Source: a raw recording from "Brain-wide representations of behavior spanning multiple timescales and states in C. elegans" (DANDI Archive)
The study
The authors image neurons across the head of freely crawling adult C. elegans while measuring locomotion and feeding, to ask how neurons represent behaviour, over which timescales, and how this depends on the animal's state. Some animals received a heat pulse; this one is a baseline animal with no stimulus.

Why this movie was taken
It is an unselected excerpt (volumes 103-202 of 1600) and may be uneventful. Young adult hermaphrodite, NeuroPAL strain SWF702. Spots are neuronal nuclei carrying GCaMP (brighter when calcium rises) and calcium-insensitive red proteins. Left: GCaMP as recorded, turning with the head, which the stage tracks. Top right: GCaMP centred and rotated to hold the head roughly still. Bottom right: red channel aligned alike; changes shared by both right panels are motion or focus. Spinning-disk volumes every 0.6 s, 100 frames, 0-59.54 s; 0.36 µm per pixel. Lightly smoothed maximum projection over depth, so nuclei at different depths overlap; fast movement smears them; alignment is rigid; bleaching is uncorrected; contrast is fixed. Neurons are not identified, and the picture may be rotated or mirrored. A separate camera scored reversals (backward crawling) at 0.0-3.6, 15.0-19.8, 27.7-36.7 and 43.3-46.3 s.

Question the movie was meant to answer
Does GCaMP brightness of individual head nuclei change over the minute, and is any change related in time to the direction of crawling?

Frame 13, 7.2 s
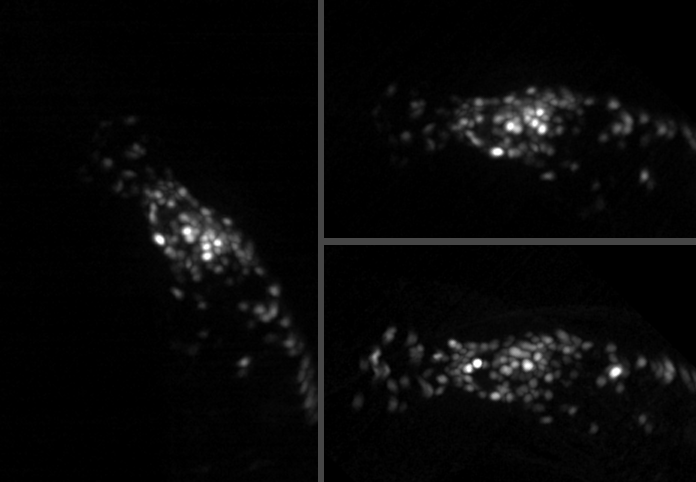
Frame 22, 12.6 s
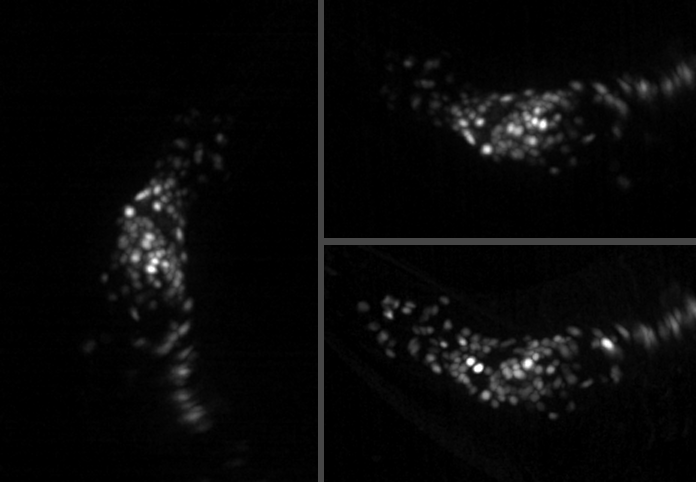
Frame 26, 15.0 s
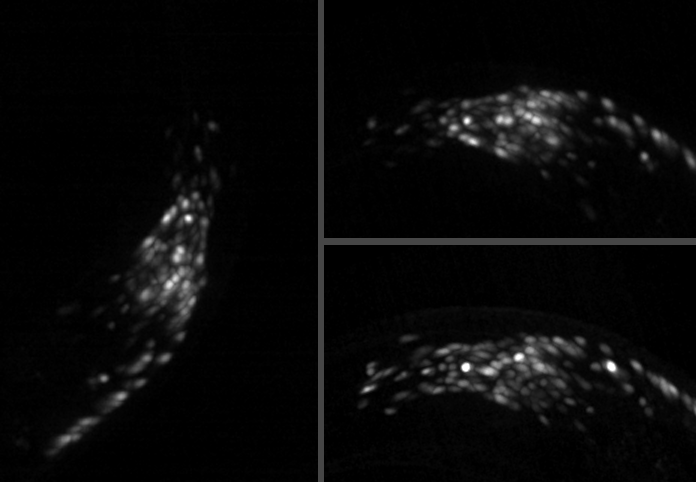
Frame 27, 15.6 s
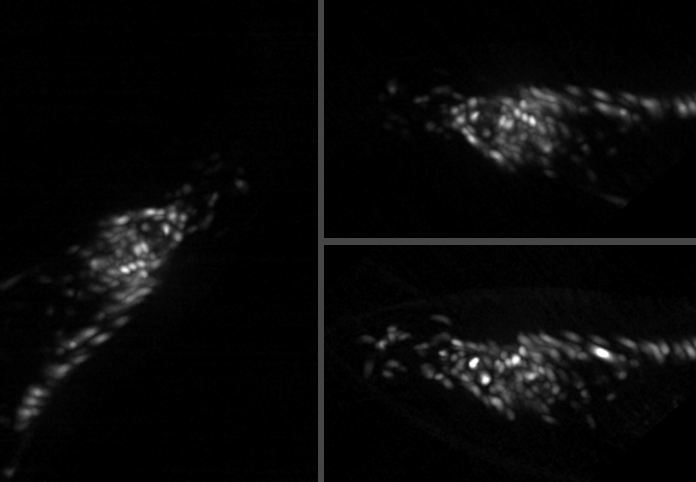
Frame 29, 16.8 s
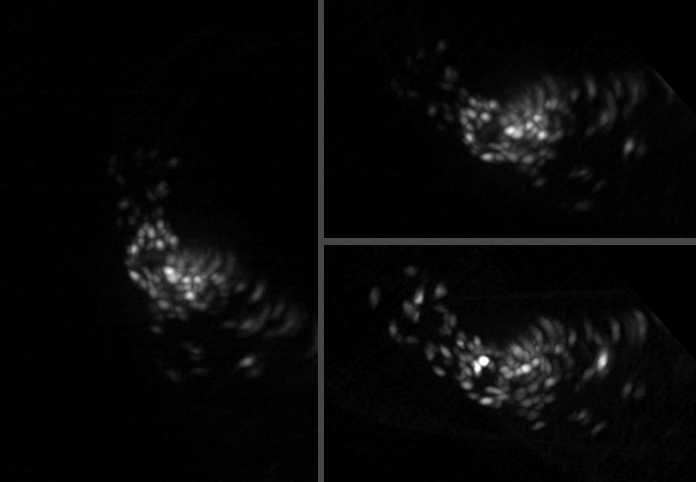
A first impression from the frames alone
A forward-run neuron whose calcium lasts about the same time in two uninterrupted runs, then switches itself off. Frames: its GCaMP rises at about 5.4 s and fades at 12.6-14.4 s, before reversal 2. It rises again at about 48.7-49.3 s and fades by 56.5-57.1 s with forward crawling continuing, sharp nuclei and nearly steady red. Both plateaus last roughly 7-8 s and outlive opposite head bends. In run 3 it is bright by 41.5 s and falls only after reversal 4 begins, which looks like truncation. Inference: this could be a self-limited plateau triggered at run onset, rather than a readout of direction or bend phase. Speed is an alternative. RID is known to rise in forward crawling, but this cell has no identity, and the run-2 rise was weaker and later.

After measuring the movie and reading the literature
A nerve cell that brightens during forward crawling
One nucleus at the edge of the worm's head brightens over a few seconds in each forward run and dims in reversals; this minute cannot tell a slow readout of forward crawling from a timed pulse, but a similarly placed nucleus in one other worm stayed bright for about 20 seconds.

Stated first: the test that would decide between a timed pulse and a slow forward readout cannot be done in this movie. A fixed pulse of 5-8 s at run onset fits the cell as well (r = 0.84-0.85) as filtered velocity (0.84) or direction (0.81), and within forward runs the cell does not follow speed at zero lag (r = -0.05; 0.46 at 3 s lag, n = 48 frames). The excerpt has only two runs longer than 10 s.

What is seen is solid. The nucleus, at the ganglion edge opposite the trailing row, was tracked in red with every frame checked. Its GCaMP/red ratio rises in 4 of 4 forward runs and falls in or before 3 of 3 later reversals, while the ganglion-wide ratio stays flat. In 2 of 2 long runs it falls before any reversal: from about 1.5 to 0.94 by 14.4 s in run 1, and from 1.55 to 1.10 near 56 s in run 4. Three of eight neighbour sites also fell in the run-4 tail, so that fall is not proven unique to this cell.

The wording of the first reading goes too far. The cell does not switch off in run 4: it settles above twice its reversal level and GCaMP rises again. Equal duration depends on threshold, 7.2 v 11.4 s at ratio 1.0 but 6.0 v 6.0 s at 1.3. The flat tops are partly made by display clipping, up to 27 of about 49 pixels, and depth projection can mix neighbours.

One other animal speaks to duration. In rec_16049394 a nucleus matched by position is at or above 1.0 in 28 of 29 valid frames over 38.5-59.5 s of forward crawling, unclipped, against 0.45 in reversal. There a 7.5-s pulse fits at 0.53 and filtered velocity or direction at 0.88, although shifted velocity reaches 0.81. It declines mildly, 1.37 to 1.16. In rec_16049385 the counterpart rises in 4 of 5 runs, all too short to separate models. In rec_16049360 the fit does not beat chance (11% of shifts). Two further movies gave no quantified counterpart.

I favour a slow forward-linked signal with some within-run decline; cause, identity and homology are untested. RID is the nearest known case: low in reversals, rising in forward movement with a lag, falling at reversal (PMC5120884), and correlated with velocity (PMC6892467). Single neurons more active in forward crawling are known from whole-brain work (PMC8439659). The source paper could not be opened. Little is new beyond the incomplete fall.

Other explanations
1. Self-limited pulse of fixed length triggered at run onset (about 0.12). For: r = 0.84-0.85 in this movie and 0.85 in rec_16049385, there slightly above filtered velocity (0.80); but runs there are 5-7 s long, so cannot separate it from direction, which also gives 0.85. Against: incomplete fall in run 4, threshold-dependent width, clipping, and about 20 s of brightness in 1 of 1 long run in another animal, if the cell is the same.
2. Forward readout with partial within-run adaptation (about 0.35, overlaps the main reading). For: 2 of 2 long runs here fall before a reversal; rec_16049394 declines from 1.37 to 1.16. Adding adaptation raises the fit only from 0.84 to 0.86 and the rec_16049394 decline accompanies slowing.
3. Head-bend (RME-like) signal (about 0.05). Against: no correlation, crude measure.
4. Motion, focus, bleaching, projection overlap or clipping (under 0.05 for the rises and falls; likely contributor to flat tops). Against: red and ganglion-wide controls and repeated rises; 3 of 8 neighbour sites also fell in the run-4 tail, so local overlap or alignment error could add to that fall.

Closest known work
Nearest: PMC5120884 (opened, passages). RID calcium is low in reversals, rises in forward movement, typically peaks about 10 s after the velocity rise, and falls at reversal. Same: forward link, slow rise, fall in reversal. Differs: identified cell there, shorter lag here; no fixed duration in the passages read. Left as possibly new: only the incomplete within-run fall, which is 2 runs of one cell.
PMC6892467 (opened, passages): RID correlates with velocity, rises on backward-to-forward switches, falls on the inverse. Same sign, identified cell.
PMC8439659 (opened, passages): whole-brain recording in moving worms; some neurons more active in forward crawling. Same kind of finding, mostly unidentified.
PMC4854516 (opened, passages): RMED/V follow head bending; this cell does not by my crude measure.
PMC7014571 (title and opening only): slow population dynamics nesting faster motor ones.

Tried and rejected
Main movie: 15 smeared or doubtful frames excluded (5-8, 26, 27, 34, 45, 48, 51, 54, 61, 62, 67, 76); frames 42, 71, 73 placed by hand.
Model comparison in the main movie could not separate pulse, direction and velocity.
rec_16049394: an early reference at frame 41 was a neighbouring reversal-active nucleus and was dropped; filtered velocity r = 0.88 v circular-shift maximum 0.81, a narrow margin. Before its reversal, ratio dips to 0.95-0.98 at 12 s while forward.
rec_16049360: restricted to 25 frames before 34 s; r = 0.83 but 11% of shifts do as well (maximum 0.86), so not significant. My earlier r = 0.78 included unreliable late tracking and is withdrawn.
rec_16049385: r = 0.80, shift maximum 0.49; two apposed nuclei at the apex, so cell choice is uncertain.
rec_16049391 and rec_16049379: viewed, no counterpart quantified.
Not possible here: full 1600 volumes, NeuroPAL identity, frame-rate velocity.

